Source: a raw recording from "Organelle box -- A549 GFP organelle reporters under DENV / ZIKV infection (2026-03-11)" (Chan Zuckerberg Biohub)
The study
Live A549 human lung adenocarcinoma cells, each well carrying one GFP-tagged organelle marker, were imaged in 3D every 6 h on a spinning-disk confocal, in two uninfected wells, one dengue-infected well and one Zika-infected well per marker. The collection allows organelle markers to be compared with and without infection.

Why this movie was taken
It is one field of uninfected control well B1, one of many fields and not chosen for what it shows. Two grey panels show the same field. Left: GFP-tagged MAP1LC3B, a marker for autophagosomes, as a maximum projection that may not span the cells' whole depth, reduced in size, gamma 0.7; the brightest parts can saturate. Right: label-free phase reconstructed from brightfield, one plane. No channel reports infection, and no virus was added to this well. Scale 0.353 µm per pixel. Only 4 frames, at 0, 6, 12 and 18 h after the first frame; cells can move, divide or detach unseen between them. Contrast is fixed; bleaching, drift and focus are uncorrected. Fields of one well may overlap and are not independent replicates.

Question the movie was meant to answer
How do the MAP1LC3B signal, its distribution, and the cells' number and shape compare across 18 h without virus, as a reference for the infected wells?

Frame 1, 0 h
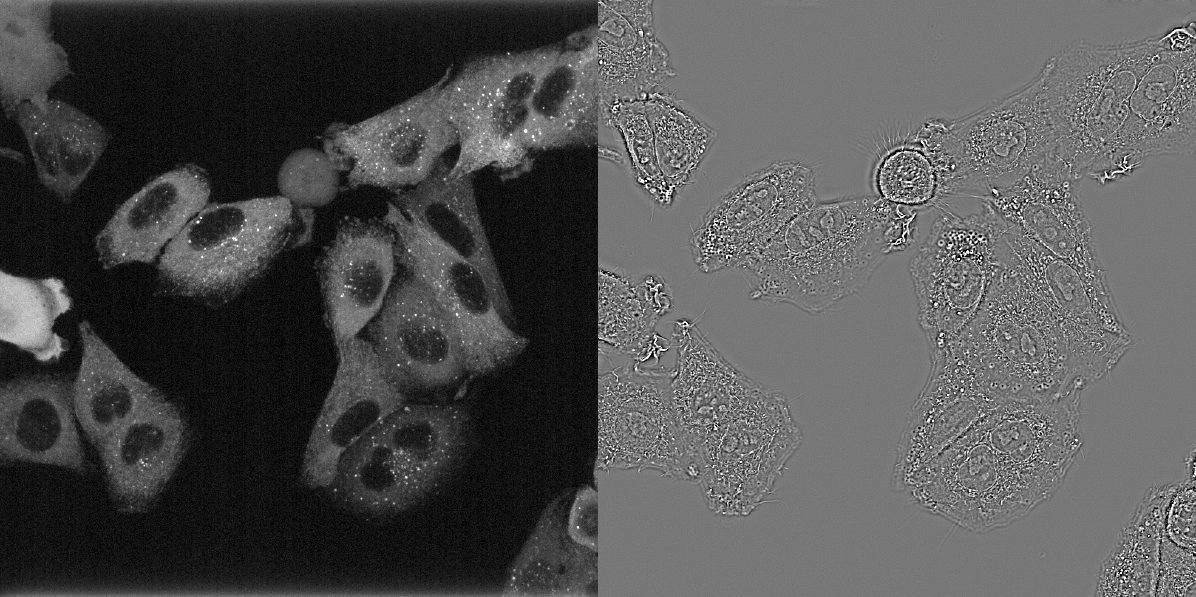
These A549 lung adenocarcinoma cells are running basal autophagy, the routine recycling of cytoplasm that dengue or Zika might alter in the infected wells. LC3B normally exists as a soluble pool and a pool conjugated to the lipid phosphatidylethanolamine on forming autophagosomes, which later fuse with lysosomes. GFP-LC3B therefore reports both: the cytoplasmic haze is mostly unconjugated protein, while the puncta are probably autophagosomes or young autolysosomes, since GFP tends to dim in acid. Puncta count gives a standing balance between formation and clearance, not flux.

At 0 h most cells hold a strong diffuse pool and a scattering of small puncta, often clustered beside the nucleus, where autophagosomes commonly travel along microtubules to meet lysosomes; the densest cluster lies between the two nuclei of a binucleate-looking cell low in the central island. Nuclei mostly stand out as LC3B-poor ovals, but a smooth cell at the upper left has LC3B throughout its nucleus and almost no puncta. Reporter level differs widely: one cell at the left edge is about two to five times brighter than its neighbours, so brightness alone does not measure autophagy.

The cells form spread, sub-confluent islands with ruffled edges and open space to grow into. One has rounded up, with fine fibres radiating from its rim and diffuse LC3B with no dark nucleus. This suggests mitosis, with retraction fibres holding it to the substrate and the nuclear envelope broken down, although chromosomes are unlabelled and a detaching cell remains possible.

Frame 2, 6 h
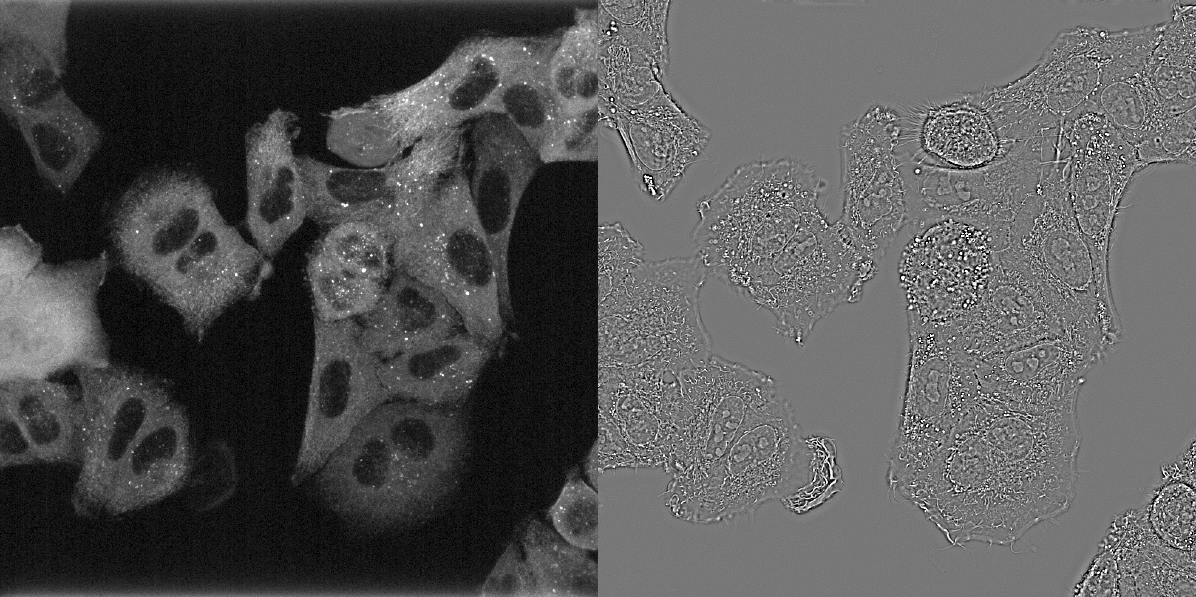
The islands keep basal autophagy going while cells spread, rearrange and probably divide. The round cell is gone, and two spread cells with LC3B-poor nuclei, one lobed, now lie near its site. That favours completed mitosis, although the division went unseen and neighbours could have moved in. Beside them, another cell has rounded up with retraction fibres and almost no puncta, probably in or entering mitosis, when autophagosome formation is repressed (PMC7138195).

The LC3B-bright cell at the left edge has spread and is about a fifth dimmer, while the typical level across all cells has not fallen, so general bleaching is an unlikely cause; thinning may contribute. The pair to its right has lost the visible gap between its bodies; close overlap is likelier than fusion.

Puncta change most in two central-island cells, in opposite directions. The binucleate-looking cell has lost about three quarters of its puncta and its cluster between the nuclei, through clearance, reduced formation or dispersal, although focus could contribute. Another cell, which already had refractile granules packed beside its nucleus at 0 h, has contracted, and granules now fill it. LC3B puncta crowd around two LC3B-poor zones of roughly nuclear size, so this may be two nuclei or two overlapping cells as easily as a stressed cell. The granules could be lipid droplets or lysosome-related bodies; most show no clear match to the puncta.

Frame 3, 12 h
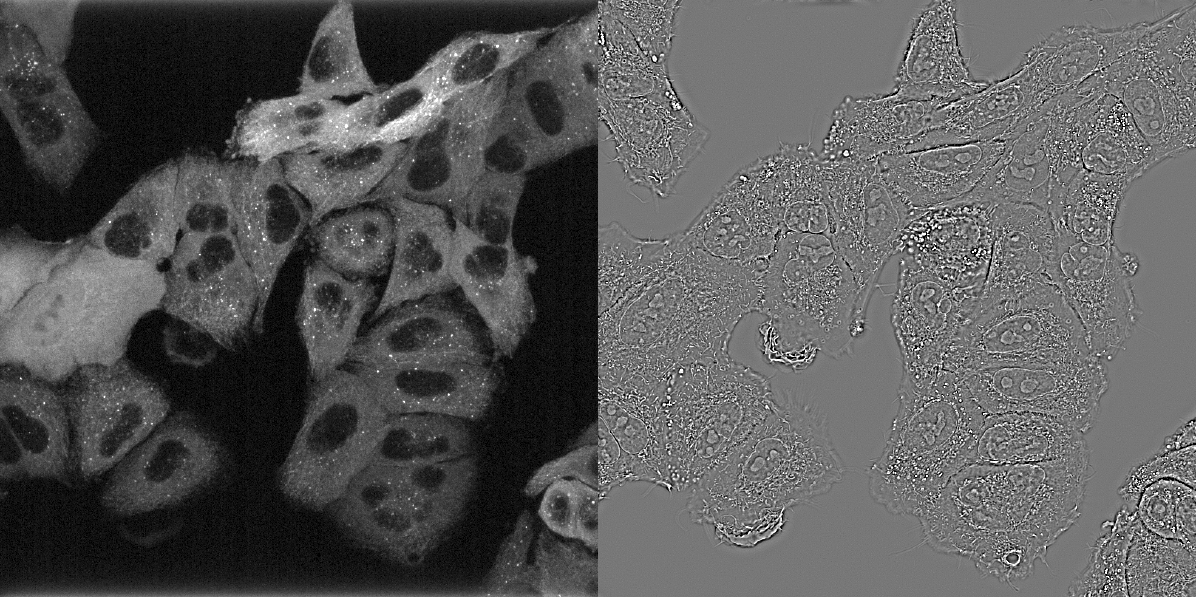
The cells keep migrating and probably dividing, and the left and central islands have joined as cells spread into the gap between them. The cell rounded up at 6 h is gone, so it has probably respread or divided. Near its site LC3B-bright cells now lie flat, one with two small, close nuclei, but they are about twice as bright as the round cell was and match the bright neighbour that overlay it. Dimmer cells beside them are equally plausible daughters. Distinct borders now separate cells in the joined region, favouring overlap over fusion for the earlier pair. Below the LC3B-bright left-edge cell, two previously abutting nuclei now lie in separate cells, one advancing behind a ruffled, LC3B-poor lamella.

Two cells now occupy the granular cell's site: one still granular, with puncta gathered centrally, and a smoother one with its own puncta. Together they hold about as many puncta as the contracted cell did, so the 6 h crowding may have come from two cells or a division rather than a burst of autophagy. Low in the island, where a cell had two large nuclei, one cell now has several smaller LC3B-poor bodies and a second lies across a new border. Abnormal division, nuclear folding or an arriving neighbour could explain this.

The left-edge bright cell has flattened further, with LC3B throughout its nucleus and few puncta. Soluble reporter alone does not explain that, because equally bright upper-edge cells keep dark nuclei and clear puncta; its LC3B may be poorly conjugated or partly cleaved. A second smooth, bright cell is partly in view behind it. Elsewhere, puncta remain scattered or juxtanuclear, indicating no field-wide shift in autophagosome abundance, though flux could still have changed.

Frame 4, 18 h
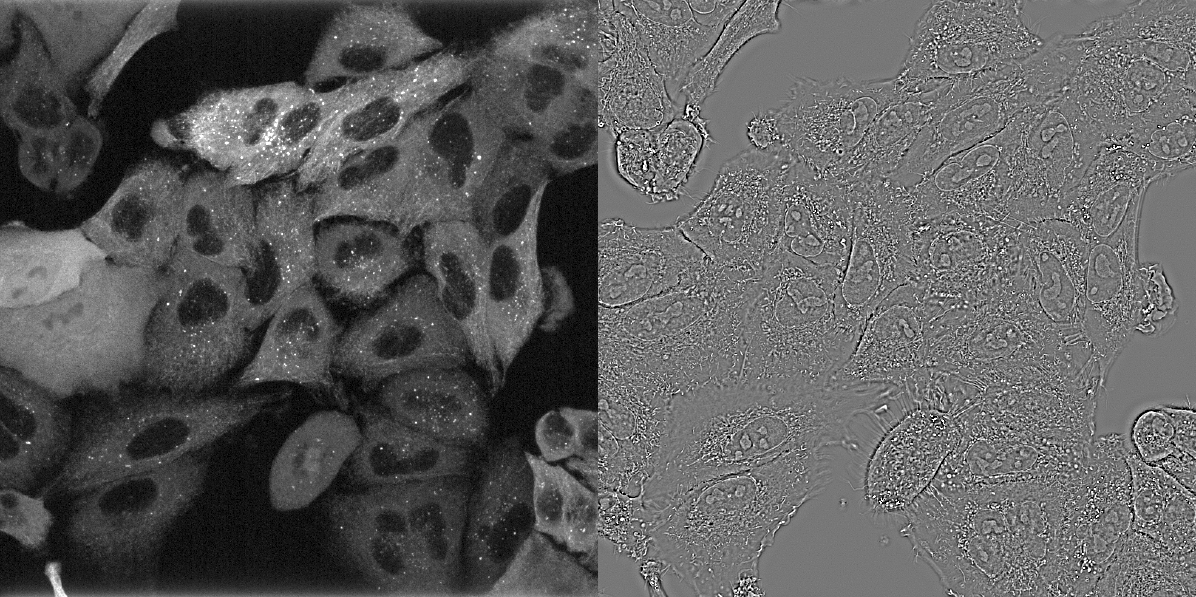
The cells keep spreading and packing together, closing the cleft inside the island and extending broad, LC3B-poor lamellae from the lower-left cells toward it. The earlier granular cell, or one at its site, has lost most of its refractile granules and looks smoother, while its puncta remain about as numerous as at 12 h. It has survived if it is the same cell, but the granules changed without a matching fall in LC3B puncta.

The clearest LC3B change is local. In the LC3B-bright cells along the island's upper edge, puncta that stand well above the cytoplasm are about twice as dense as in the bright cells there at 12 h, and they cluster between two adjacent nuclei. Autophagosomes may be forming faster, clearing more slowly or gathering near the microtubule-organising centre; high reporter expression may also promote aggregates. The rest of the field shows no comparable rise, so a field-wide autophagy response is unlikely.

One lower cell has contracted into an oval held by retraction fibres, at the site of a spread cell with the same LC3B level at 12 h. Two LC3B-poor bands, one fainter and about 8 µm from the other, flank an LC3B-richer core. This is probably mitosis, perhaps anaphase with chromosome masses on either side of the spindle, though chromosomes are unlabelled. At the upper left, a spread cell's site now holds a compact, notched pair with two nuclei, which may be separating daughters. At the left edge, the bright cell partly in view at 12 h has become more exposed beside the broad, dimmer one. Such variation is the uninfected baseline.

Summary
These A549 cells sustain basal autophagy while spreading, packing together and probably dividing. GFP-LC3B reports a soluble cytoplasmic pool plus puncta, probably autophagosomes or young autolysosomes. Puncta number reflects the balance of formation and clearance, not flux.

At 0 h, the cells form separate islands, with small puncta scattered or beside LC3B-poor nuclei, and one cell has rounded up, probably in mitosis. By 6 h it is gone, spread cells lie near its site, and another cell has rounded next to them. A binucleate-looking cell has lost about three quarters of its puncta, while a contracted granular cell, or two overlapping cells, shows crowded puncta around two LC3B-poor zones. By 12 h, the second round cell is gone, the left and central islands have joined, and two cells occupy the granular cell's site. By 18 h, the cleft in the island has largely closed and most granules at that site are gone, though its puncta persist. LC3B-bright cells on the upper edge now hold juxtanuclear clusters of puncta. A lower cell has contracted on retraction fibres around an LC3B-rich core flanked by LC3B-poor bands, probably in mitosis. No division was followed from start to finish.

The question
The movie answers partly. Most cells keep a diffuse LC3B pool with scattered or juxtanuclear puncta. Puncta density shows no field-wide rise, at roughly 29, 23, 27 and 24 per 1000 µm² of cell area across the four frames, and the typical diffuse level is steady, so strong bleaching is unlikely. The clearest departures are local: the binucleate-looking cell's loss and the granular site's crowding at 6 h, and the upper-edge clusters at 18 h. Nuclei in view increase from roughly 22 at 0 h to the high 30s at 18 h by rough count, through division, migration or both. Cell-covered area rises from about 35% to 65% of the field as separate islands become a more continuous, packed sheet with broad lamellae at its edges. Six-hour gaps, varied reporter level, and projection and focus limits restrict comparison. One field cannot measure flux, well-to-well variation or any effect of infection.

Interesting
1. The granular cell's refractile granules are present at 0 h, fill the contracted cell at 6 h and are mostly gone from its site at 18 h, whereas puncta there are similar at 0, 12 and 18 h. The granules and LC3B puncta show little overlap. Lipid droplets or lamellar-body-like organelles are possible, since A549 cells can form multilamellar bodies in long-term culture (PMC5085087). The 6 h crowding may reflect two cells or a division rather than induced autophagy. Faster imaging with neutral-lipid dye, LAMP1 and DNA labels would separate these.

2. LC3B fills the nuclei of smooth, puncta-poor cells at the left edge, sparing small patches that are probably nucleoli, whereas most nuclei are LC3B-poor. One such cell at the upper left shows this from 0 h at only moderate brightness, while equally or more intense upper-edge cells keep dark nuclei and clear puncta. High expression alone is therefore a poor explanation. In COS-7 and HeLa cells, soluble EGFP-LC3 is normally enriched in the nucleus, even when it cannot be lipidated (PMC2843706), so altered nuclear retention, weak conjugation or cleaved GFP are candidates; overlying cytoplasm in the projection may contribute. Single optical sections, a GFP blot and endogenous LC3B staining would test this.

3. Some cells appear to hold paired or lobed nuclei, including one low in the central island. It shows two large nuclei at 0 and 6 h, but several smaller LC3B-poor bodies at 12 h with a second cell across a new border. The early persistence suggests failed cytokinesis or fusion; the later change could be abnormal division, nuclear folding or a neighbour moving in. Membrane and DNA labels with imaging every few minutes would distinguish them, and show whether the loss of puncta by 6 h precedes a division.

